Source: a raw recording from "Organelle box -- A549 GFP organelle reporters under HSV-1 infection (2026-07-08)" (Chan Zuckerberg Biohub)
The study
Live A549 human lung adenocarcinoma cells, each well carrying one GFP-tagged organelle marker, are filmed either uninfected or infected with mCherry-tagged herpes simplex virus 1 (HSV-1) at MOI 3, on a spinning-disk confocal.

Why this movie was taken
It is one of 18 uninfected control fields (wells A3 and D3) for this marker, to be compared with 32 infected fields (wells B3 and C3). It was not chosen for what it shows and may be uneventful. No virus was added to this well. Four panels show the same field: top left, GFP-tagged TOMM70, marking the mitochondrial outer membrane (maximum projection, which may not span the cells' whole depth); top right, label-free phase, one plane; bottom left, the virus's mCherry channel, one plane; bottom right, Hoechst (DNA), one plane. There are 7 frames, every 3 h from 0 to 18 h, timed from virus addition in the infected wells. Scale 0.351 µm per pixel. Fluorescence is shown at fixed contrast with gamma 0.7; the brightest parts can saturate. Bleaching, drift and focus are uncorrected. Cells can move, divide or detach unseen between frames.

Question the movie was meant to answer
Without virus, what do the mitochondria, nuclei and cells look like over 18 h, and what, if anything, changes?

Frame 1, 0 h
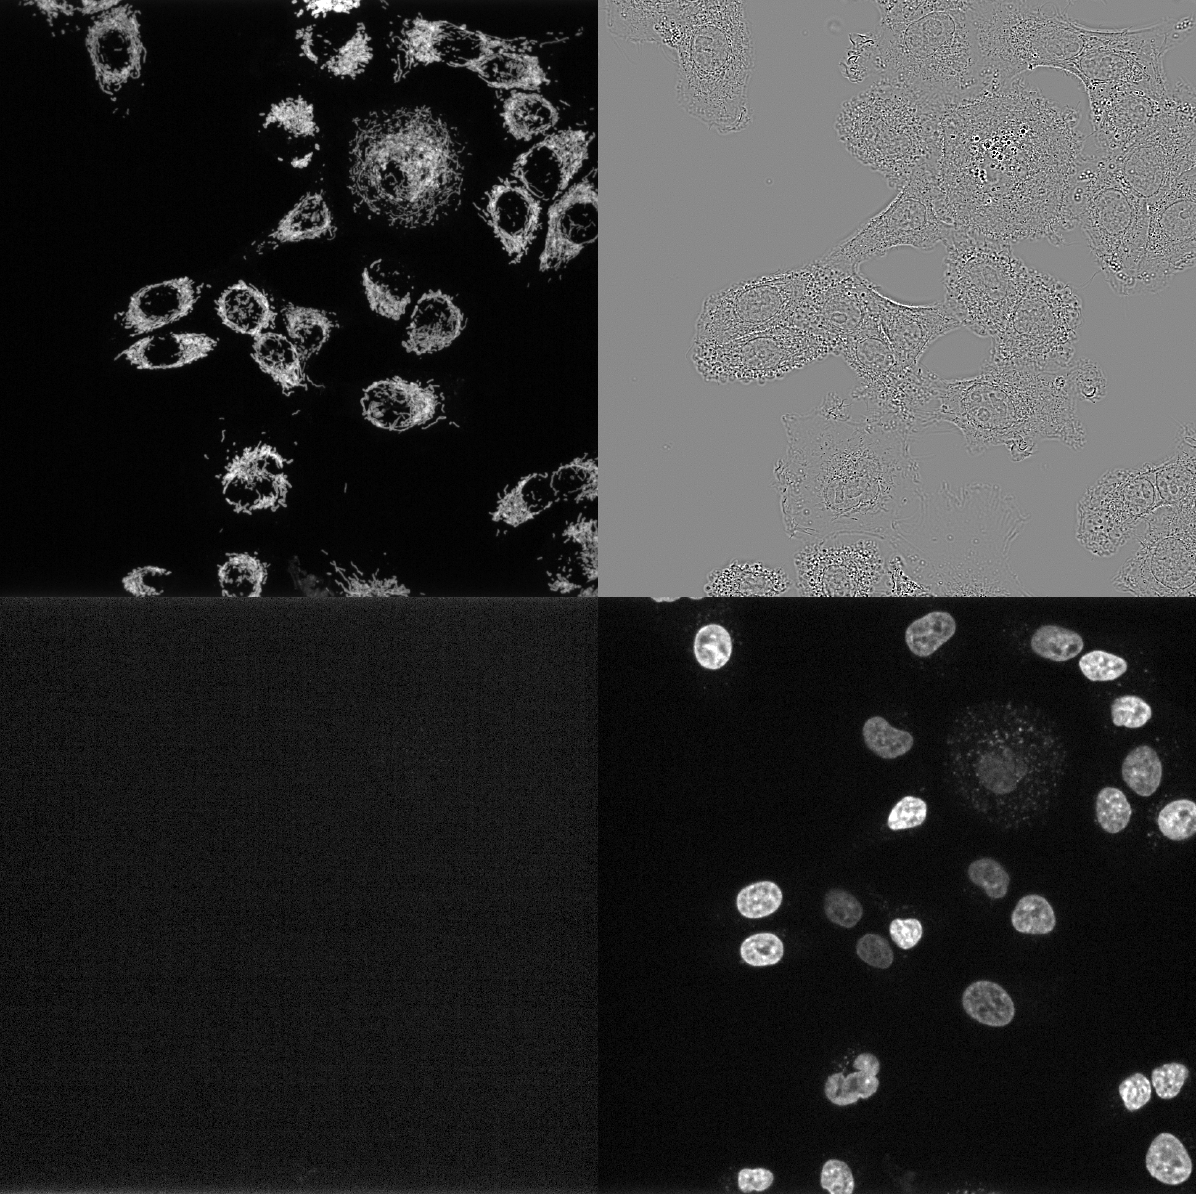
These A549 cells are in ordinary interphase growth, setting the uninfected baseline for how HSV-1 might alter mitochondria and nuclei. TOMM70 is an outer-membrane receptor that takes in chaperone-delivered precursor proteins, so its GFP tag outlines each mitochondrion without directly reporting membrane potential or ATP output. In cells generally, fusion and DRP1-driven fission balance the network, while microtubule motors position it.

Here, most cells hold threadlike mitochondria packed around the nucleus, often denser on one side, with a few tubules reaching into thin cytoplasm. Phase shows that the cells extend well beyond this network, spread and joined in islands with open space left to grow into. The mCherry channel shows no cell-associated signal, as expected without virus.

Most nuclei are smooth ovals with textured chromatin, and none shows clear mitotic condensation. Hoechst brightness differs among them, probably through DNA content, compaction, dye uptake or position relative to the single focal plane. The population is already uneven: one cell has a lobed or fragmented nucleus, possibly from an earlier faulty division. A very large, flat cell has a dim nucleus, Hoechst puncta across its cytoplasm (perhaps mitochondrial DNA or dye in lysosomes) and granules near its centre, yet its mitochondria remain long and widely spread.

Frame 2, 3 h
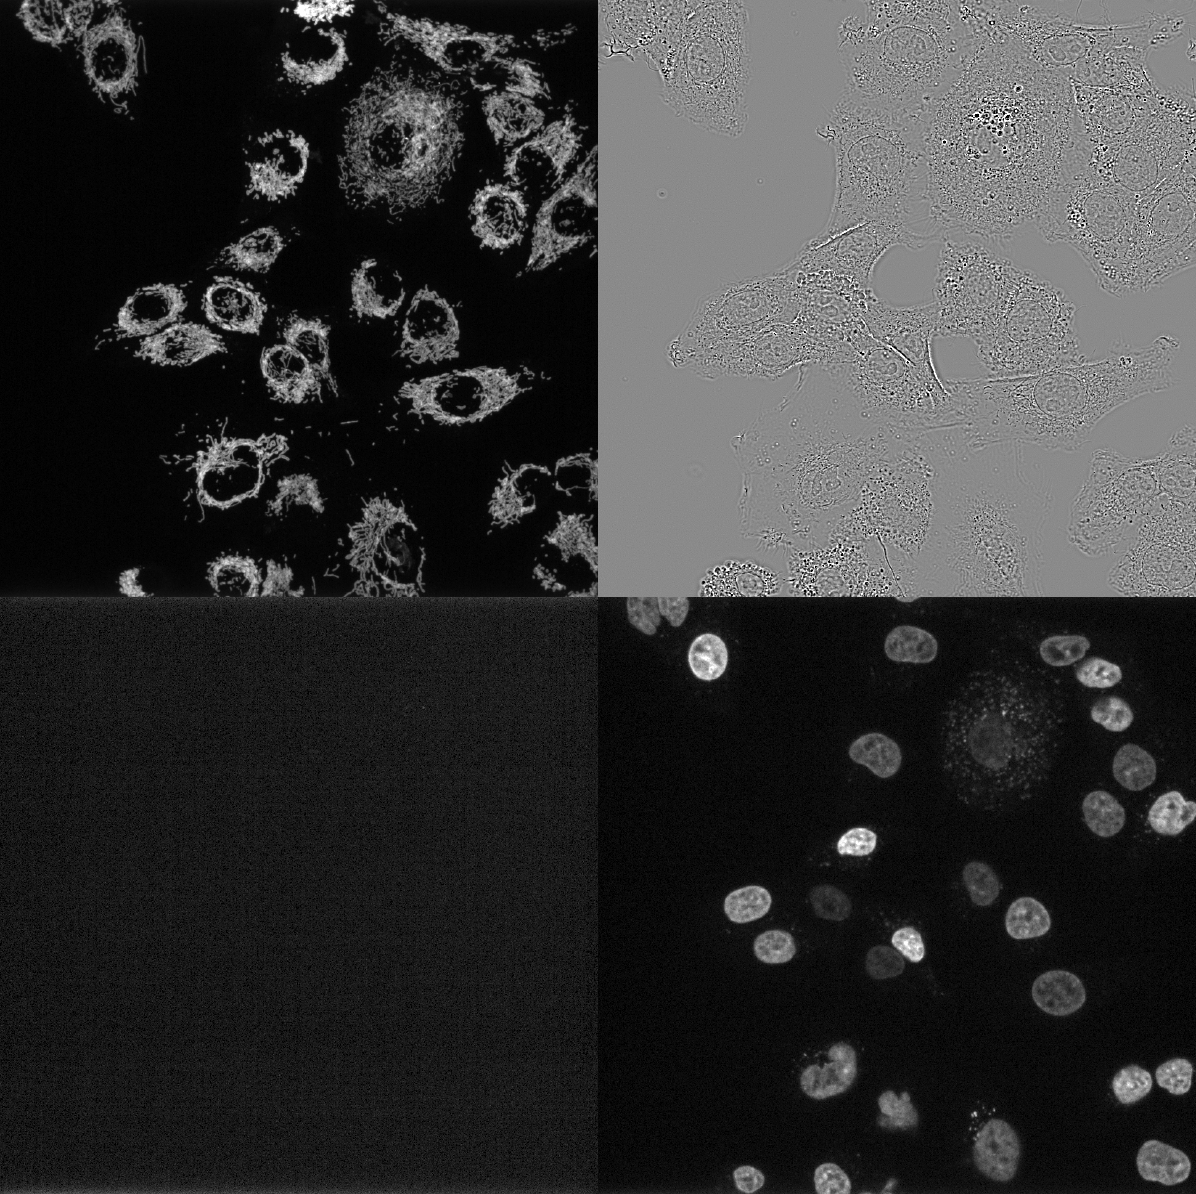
These uninfected cells are mainly migrating and spreading, and their mitochondria are carried along and repositioned rather than broken down. The clearest case is a cell in the lower centre that was compact at 0 h. Its nucleus has moved about 25 µm, and the cell now stretches toward open space with TOMM70-labelled tubules drawn out along both ends, probably by motors on microtubules that realign with the new polarity. Straight, taut borders where it meets its neighbours suggest actomyosin tension through surviving contacts. In another cell, next to the giant flat one, a patchy mitochondrial cluster now curves around the nucleus.

A large cell has moved in from below behind its thin lamella, its long mitochondria fanning outward. The lobed nucleus keeps the deep cleft it had at 0 h, while its cell's mitochondria have spread outward, and a second irregular nucleus now lies beside it. That is probably a neighbour that crawled in, though separation of the original lobes unseen between frames remains possible.

No mitotic figures or mCherry signal appear. Networks stay mostly tubular, and slight dimming could be bleaching.

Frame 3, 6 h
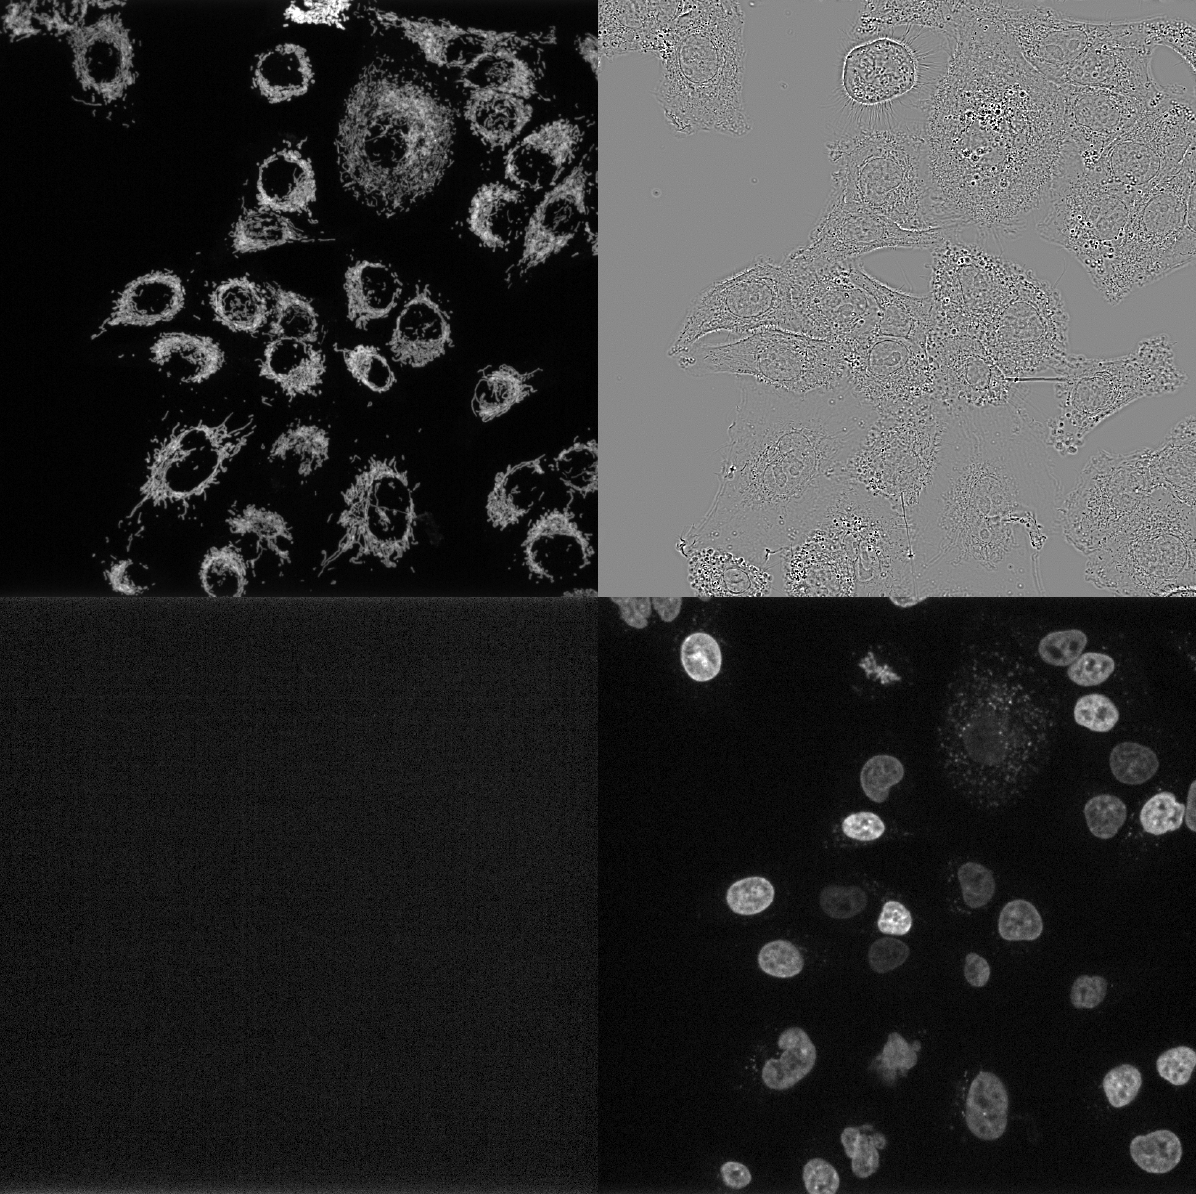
Two cells are now cycling visibly, so this uninfected population is proliferating as well as migrating. Beside the giant flat cell, a neighbour has entered mitosis. Its nucleus has become an irregular cluster of condensed chromosomes, probably in prometaphase, and the cell has rounded up, leaving retraction fibres attached to the substrate. TOMM70-labelled mitochondria ring the chromosomes and look short and crowded. In mitotic cells generally, CDK1-cyclin B drives condensation and rounding and promotes DRP1-dependent fission, while the spindle region excludes mitochondria.

The elongated migrating cell of 3 h has probably divided unseen: two small nuclei of similar brightness now flank its old position. A thin strand between them may be a lingering intercellular bridge, or a retraction fibre. Both daughters already hold tubular mitochondria, consistent with inheritance and rapid network recovery.

The notched nucleus remains one kidney-shaped body and the irregular neighbour stays separate with its own mitochondria, favouring two cells. Another lobed nucleus has come into view below. No mCherry signal appears.

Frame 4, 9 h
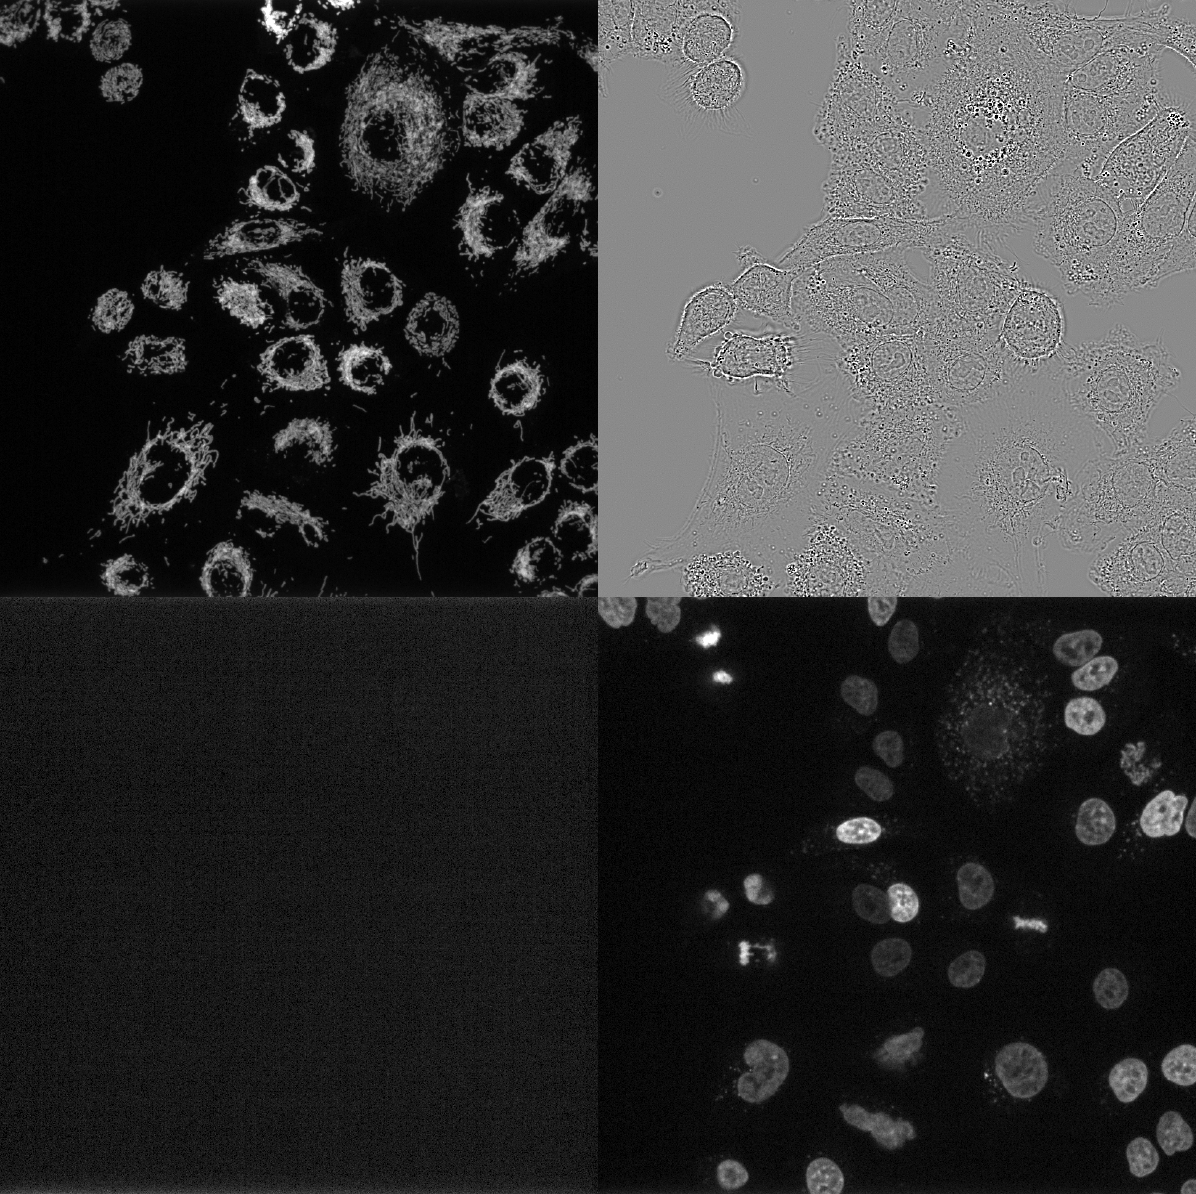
Division now dominates this uninfected field, and cells are caught at nearly every stage. One cell has condensed its chromosomes without yet rounding, beside the upper-right neighbours; one holds a metaphase plate in a rounded body, and one is in anaphase at the left. A chromatin strand spans its separating sets, with a shorter spur and a small detached piece, suggesting bridging and lagging chromosomes. Next to it, a neighbour has become two small daughters; at upper left, a pinched pair still has condensed chromatin.

TOMM70-labelled mitochondria form a dense network in the unrounded condensing cell and mostly short pieces around the metaphase plate, while the anaphase cell has a looser mix of short pieces and curved threads. This fits partial mitotic fission and partitioning, so rounding and shortened mitochondria here need no virus.

The 6 h prometaphase cell has probably divided, as has the cell below it: four modest nuclei replace two. A cell at the lower right has probably done the same unseen, with two nuclei of about 135 and 155 µm² where one of 240 µm² lay. The earlier daughters have lost their connecting strand and spread, with larger nuclei, consistent with G1 re-entry. Such clustered mitoses could reflect partial synchrony from plating or chance. No mCherry signal appears.

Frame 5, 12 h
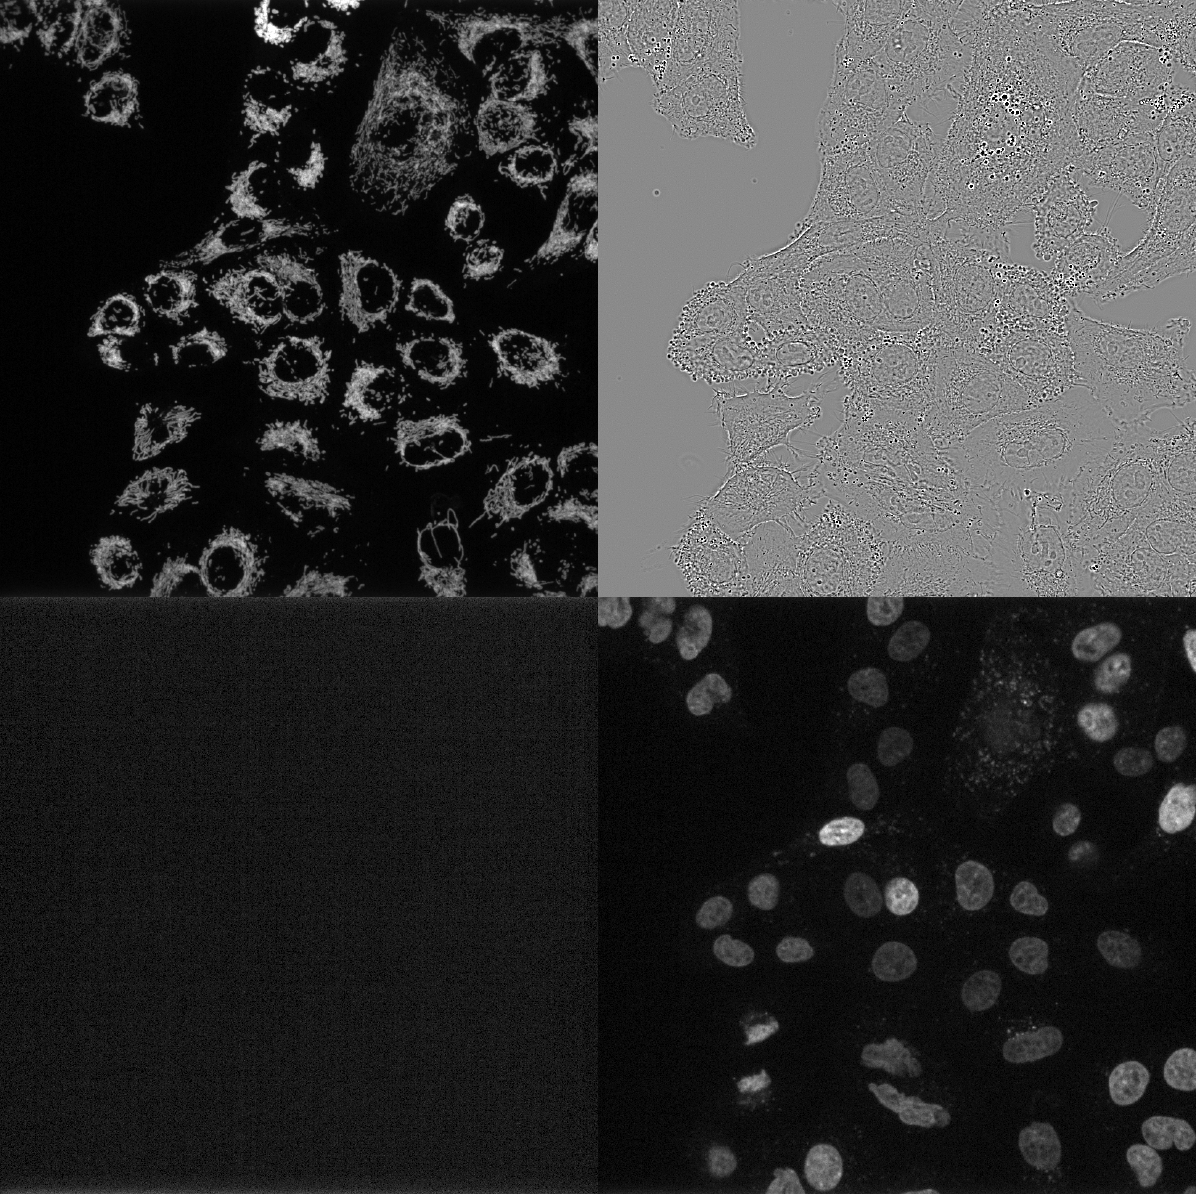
The uninfected cells have mostly come through their wave of division and are rebuilding interphase nuclei, contacts and mitochondrial networks. Where the 9 h metaphase plate lay, two smooth nuclei now sit in spread cells. The anaphase cell and its divided neighbour account for a cluster of four small nuclei. The chromatin strands flagged at 9 h have left no visible bridge or micronucleus, though one focal plane could miss a small one. The upper-left pair has decondensed and flattened. The upper-right prophase cell and one below it have probably also divided, each replaced by two small nuclei.

Division continues: the large lower-left cell with the kidney-shaped nucleus has apparently become two daughters with still-compact chromatin, probably in late telophase. Their TOMM70-labelled mitochondria are already long tubules, so network shape recovers early here, or was never fully fragmented. Falling CDK1 activity, which lets fusion outpace DRP1 fission, probably drives this.

The two irregular elongated nuclei persist undivided, and no mCherry signal appears.

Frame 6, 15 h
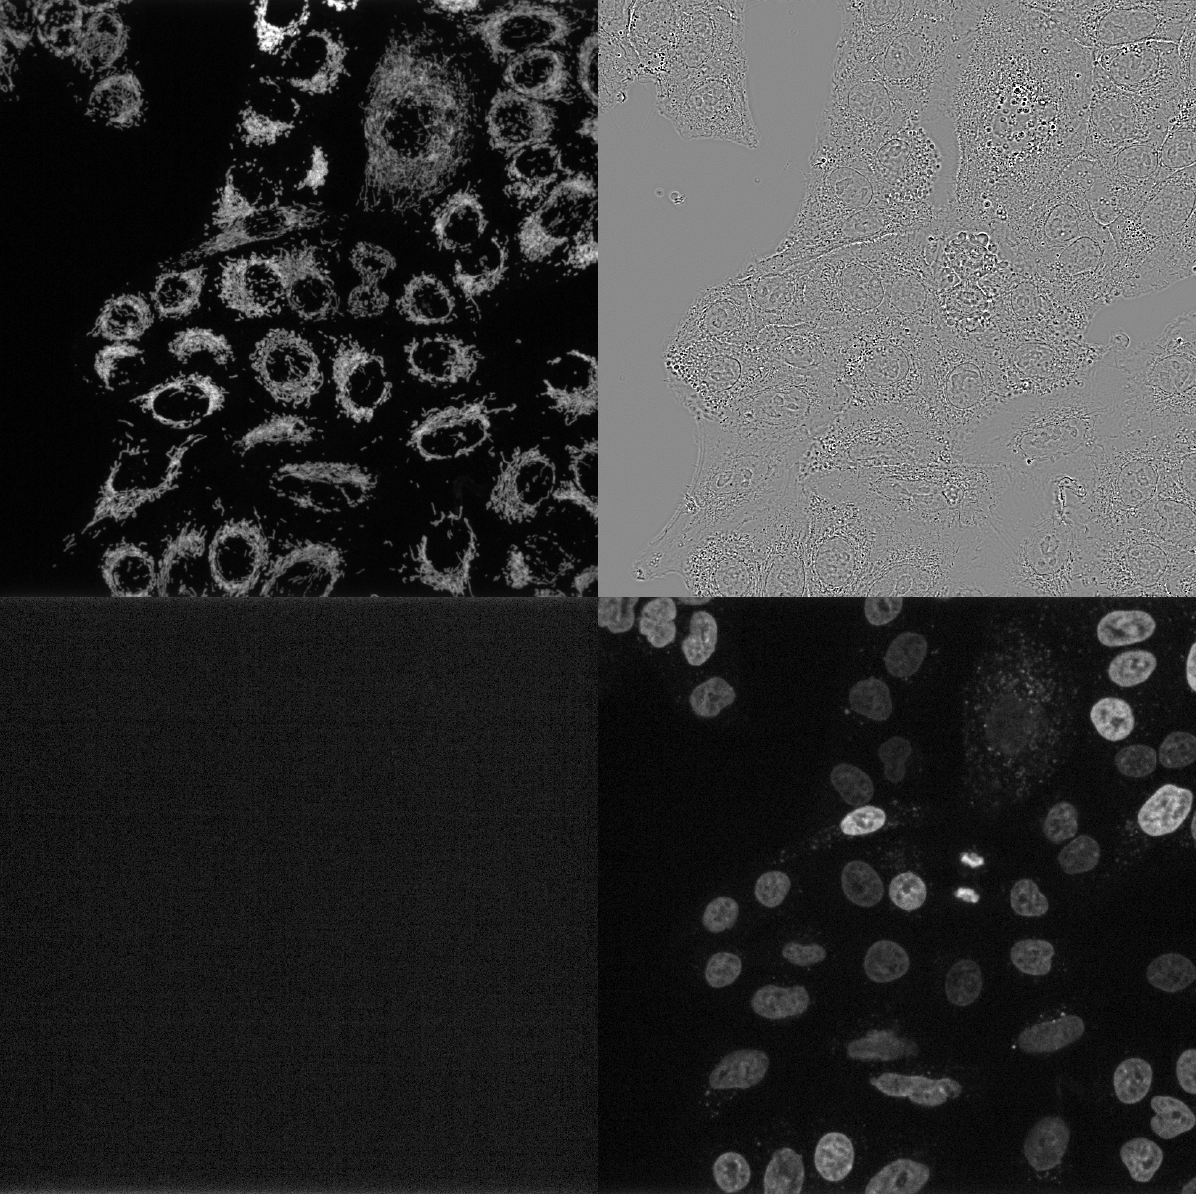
Division continues at a lower rate, while earlier daughters spread and rebuild interphase nuclei. In the middle of the island, a cell with a smooth oval nucleus at 12 h has rounded and now holds two compact chromatin sets about 12 µm apart, without a visible bridge. It is probably in late anaphase or telophase: its TOMM70-labelled mitochondria form an hourglass, narrowed where the actomyosin ring is presumably furrowing the cell, with a share on each side. Blebs crowd its surface, most clearly at one pole; in other dividing cells the polar cortex loses actin while the equatorial ring assembles (PMC8065111), which may explain them. Many mitochondria remain short tubules and threads, which supports incomplete fragmentation in at least some mitoses here.

The lower-left daughters have moved apart and their chromatin has decondensed into large ovals. One has drawn its mitochondria toward the free edge, consistent with renewed migration. The small pair below the giant cell has also flattened, with larger nuclei, and joined its neighbours.

A lower-right cell keeps its dense mitochondrial mass on one side of the nucleus, but the few long loops around the rest have given way to broken arcs and shorter pieces, through fission, transport or both. The irregular elongated nuclei remain undivided, and no mCherry signal appears.

